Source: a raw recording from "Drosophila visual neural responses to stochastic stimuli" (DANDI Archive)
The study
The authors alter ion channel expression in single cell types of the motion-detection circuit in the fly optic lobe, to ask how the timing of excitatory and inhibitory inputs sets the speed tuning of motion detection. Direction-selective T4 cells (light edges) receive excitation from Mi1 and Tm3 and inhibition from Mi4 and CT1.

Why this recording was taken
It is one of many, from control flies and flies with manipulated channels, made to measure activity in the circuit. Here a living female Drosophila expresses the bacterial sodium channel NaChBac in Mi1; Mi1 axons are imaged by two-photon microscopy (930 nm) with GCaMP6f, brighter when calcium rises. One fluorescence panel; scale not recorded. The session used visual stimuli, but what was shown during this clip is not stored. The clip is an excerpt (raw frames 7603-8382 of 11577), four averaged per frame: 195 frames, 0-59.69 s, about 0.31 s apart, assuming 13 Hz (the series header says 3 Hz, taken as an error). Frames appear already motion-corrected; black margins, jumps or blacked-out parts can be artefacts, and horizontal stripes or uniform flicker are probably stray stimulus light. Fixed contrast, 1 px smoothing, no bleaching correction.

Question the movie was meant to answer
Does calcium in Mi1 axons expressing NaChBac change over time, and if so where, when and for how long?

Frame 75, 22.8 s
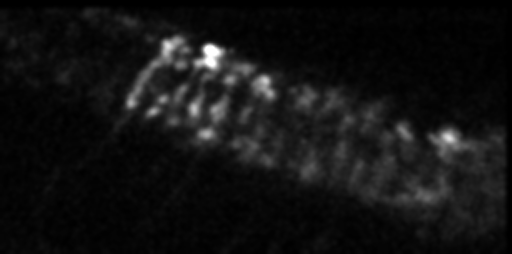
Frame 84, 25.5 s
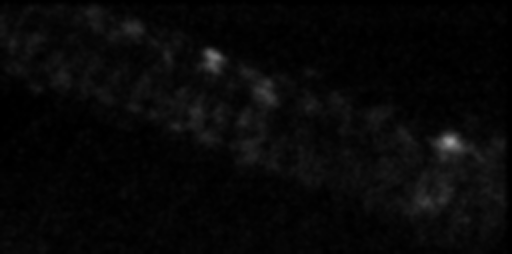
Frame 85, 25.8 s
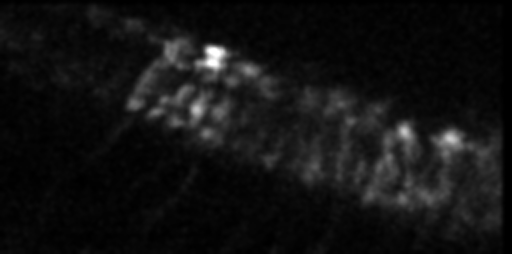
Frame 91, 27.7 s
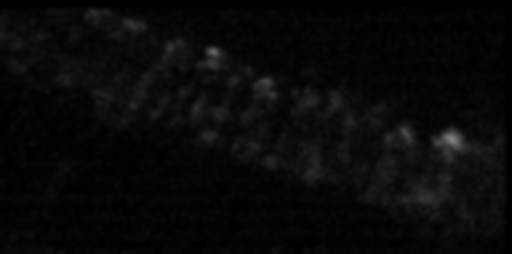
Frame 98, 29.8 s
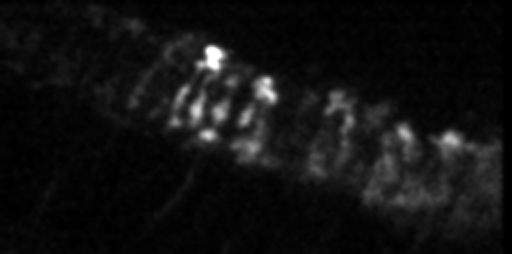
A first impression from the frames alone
An outward fibre is visible while the nearest columns are silent. Seen: at 28.9 s this fibre is clearly visible although the curved-neurite, margin and two-lobed cells are nearly dark. It is also visible, more faintly, at 18.5, 49.2, 51.1 and 59.7 s, when the curved-neurite and margin cells are low. At 35.7 s it is bright while the margin cell is dark. The notes stress fibres that brighten with the arbors, so this is an unexplained exception. Inference: the fibre may belong to a column whose deep arbor is out of plane. Alternatively, calcium may rise in the shaft without invading, or before invading, the imaged arbor, which NaChBac in the shaft could favour. The simple out-of-plane explanation is more likely.

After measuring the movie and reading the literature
The lone fibre has a faint arbor
In one fly, a thin nerve fibre that seemed to light up while its neighbours were silent brightens in step with a faint, easily overlooked arbor where it enters the band, so it is most likely a separate cell seen partly out of focus.

What could not be tested comes first: there is no z-stack to trace the fibre, the time step is 0.31 s, and none of five other movies could test the exception. Everything below concerns one fibre in one fly.

Mi1 cells are columnar, with dendrites in medulla layers M1 and M5. The first reader saw a thin fibre glowing while the nearest columns looked dark and wondered whether calcium could rise in a shaft without its arbor.

The brightening is real. At 28.9 s the fibre reaches 9.7 against noise of 1.35, while the curved-neurite, margin and two-lobed cells are at their 29th, 22nd and 5th percentiles. It is also raised at 18.5, 35.7 and 49.2 s, although the margin cell is not low at 35.7 s. It is not raised at 51.1 s, and at 59.7 s the frame is displaced. It hardly follows the named neighbours (r 0.10-0.24).

It does have a partner. A faint patch in the band, between the margin and curved-neurite cells, rose at 11 of 11 fibre events; with neighbours regressed out it was above its mean at 10 of 11. In reverse, 9 of 9 patch events came with a bright fibre, against a base rate of 32%. The correlation is 0.69, with at most 0.37 for time-shifted traces, and a patch chosen in one half of the movie predicts the other (0.66, 0.72). No distant box among 786 exceeds 0.33. In neighbour-low frames the patch is brighter when the fibre is bright, more than in any of 175 time shifts, though these frames form only five episodes. It can be seen by eye at high gain.

Some measurements go against this. Frame 61, one of the reader's times, has no patch residual above the mean, and frames 32, 51 and 131 are weak. Neighbours explain 47% of the patch's variance. The lag curve leans towards a later patch; slower arbor decay, present in two control fibres as well, is a sufficient account.

Movement does not explain it: coupling is 0.71 in still frames and 0.68 with sharpness and displacement removed. Frame averaging could hide a lead under 0.31 s but would not readily make this local coupling.

The best account is a separate Mi1 cell with its shaft in view and its arbor dim, as the first reader thought more likely. The joint brightening is seen; that they are one cell, and that focus makes the arbor dim, are inferred. The record does not mention this, and the paper could not be opened. The supposed exception dissolves and no new mechanism is needed.

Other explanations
1. Shaft calcium rises without the arbor (about 4%). For: frame 61, and weak frames 32 and 51. Against: patch rose at 11 of 11 events and is brighter in neighbour-low frames. No event is a clean shaft-only event.

2. Shaft leads arbor measurably (about 3%). For: lag curve skewed to a later patch (0.55 at +1, 0.42 at -1), and at events 61 and 117 the patch residual was higher one frame later. Against: mean shaft and patch rise in the same frame; the skew fits slower arbor decay, seen in both control fibres (next frame: fibre 0.49, 0.42, 0.03; arbor 0.83, 0.92, 0.67). Leads below 0.31 s are untested.

3. Displacement or focus alone (about 3%). For: frames 167 and 195 moved. Against: frames 95, 117, 161, 162 moved at most 1.6 px; r 0.71 in 101 still frames; fibre against sharpness -0.01. Axial movement was tested only by this proxy.

4. The fibre belongs to the margin or curved-neurite cell (about 2%). Against: r 0.10 and 0.24; two other faint branches nearby best match other pixels near those cells (0.72, 0.74).

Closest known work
Nearest opened: PMC7655108 (passages) states that Mi1 dendrites arborise in medulla layers 1 and 5. Same: a columnar cell with layered arbors, which makes an arbor where the fibre meets the band expected. Differs: receptor localisation, no calcium timing. Left as new: nothing of substance, only the pairing of one shaft with one dim arbor. 
PMC6079023 (opened, passages): Mi1 calcium in an ROI over layers 8-10. Differs: ex vivo optogenetics; no shaft-arbor comparison in the passages read. 
PMC12487611 (opened, passages): NaChBac in Kenyon cells; plateau depolarisations over 100 ms commonly reported. Differs: cell type, odour-evoked. 
PMC5435463 (opened, passages): Mi1 as a main T4 input; anatomy only. 
PMC6664352 (abstract in search only): review of calcium signals in somata, axons and dendrites.

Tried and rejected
Correlating with each obvious column at lags -3 to +3 found no partner, because the partner was not in the ROI list; the pixel map found it. The patch was chosen from this map, so split-half, time-shift and box tests were used against circularity. Checks stopped on my averaging error for box ROIs, repaired; the split-half numbers printed before the crash used a correct average. Fibre-to-arbor tests in other movies were swamped by whole-field covariation.

Processing: frames average four raw frames, smoothed 1 px, with 22 raw frames moved back. This hides leads under 0.31 s and could make a displaced average, as at frames 167 and 195. It would not readily create a local coupling between places about 70 px apart that survives in still frames. The excerpt is 780 of 11577 raw frames, so rare shaft-only events elsewhere are not excluded. 'Not real' refers to the claimed exception; the brightening is real.

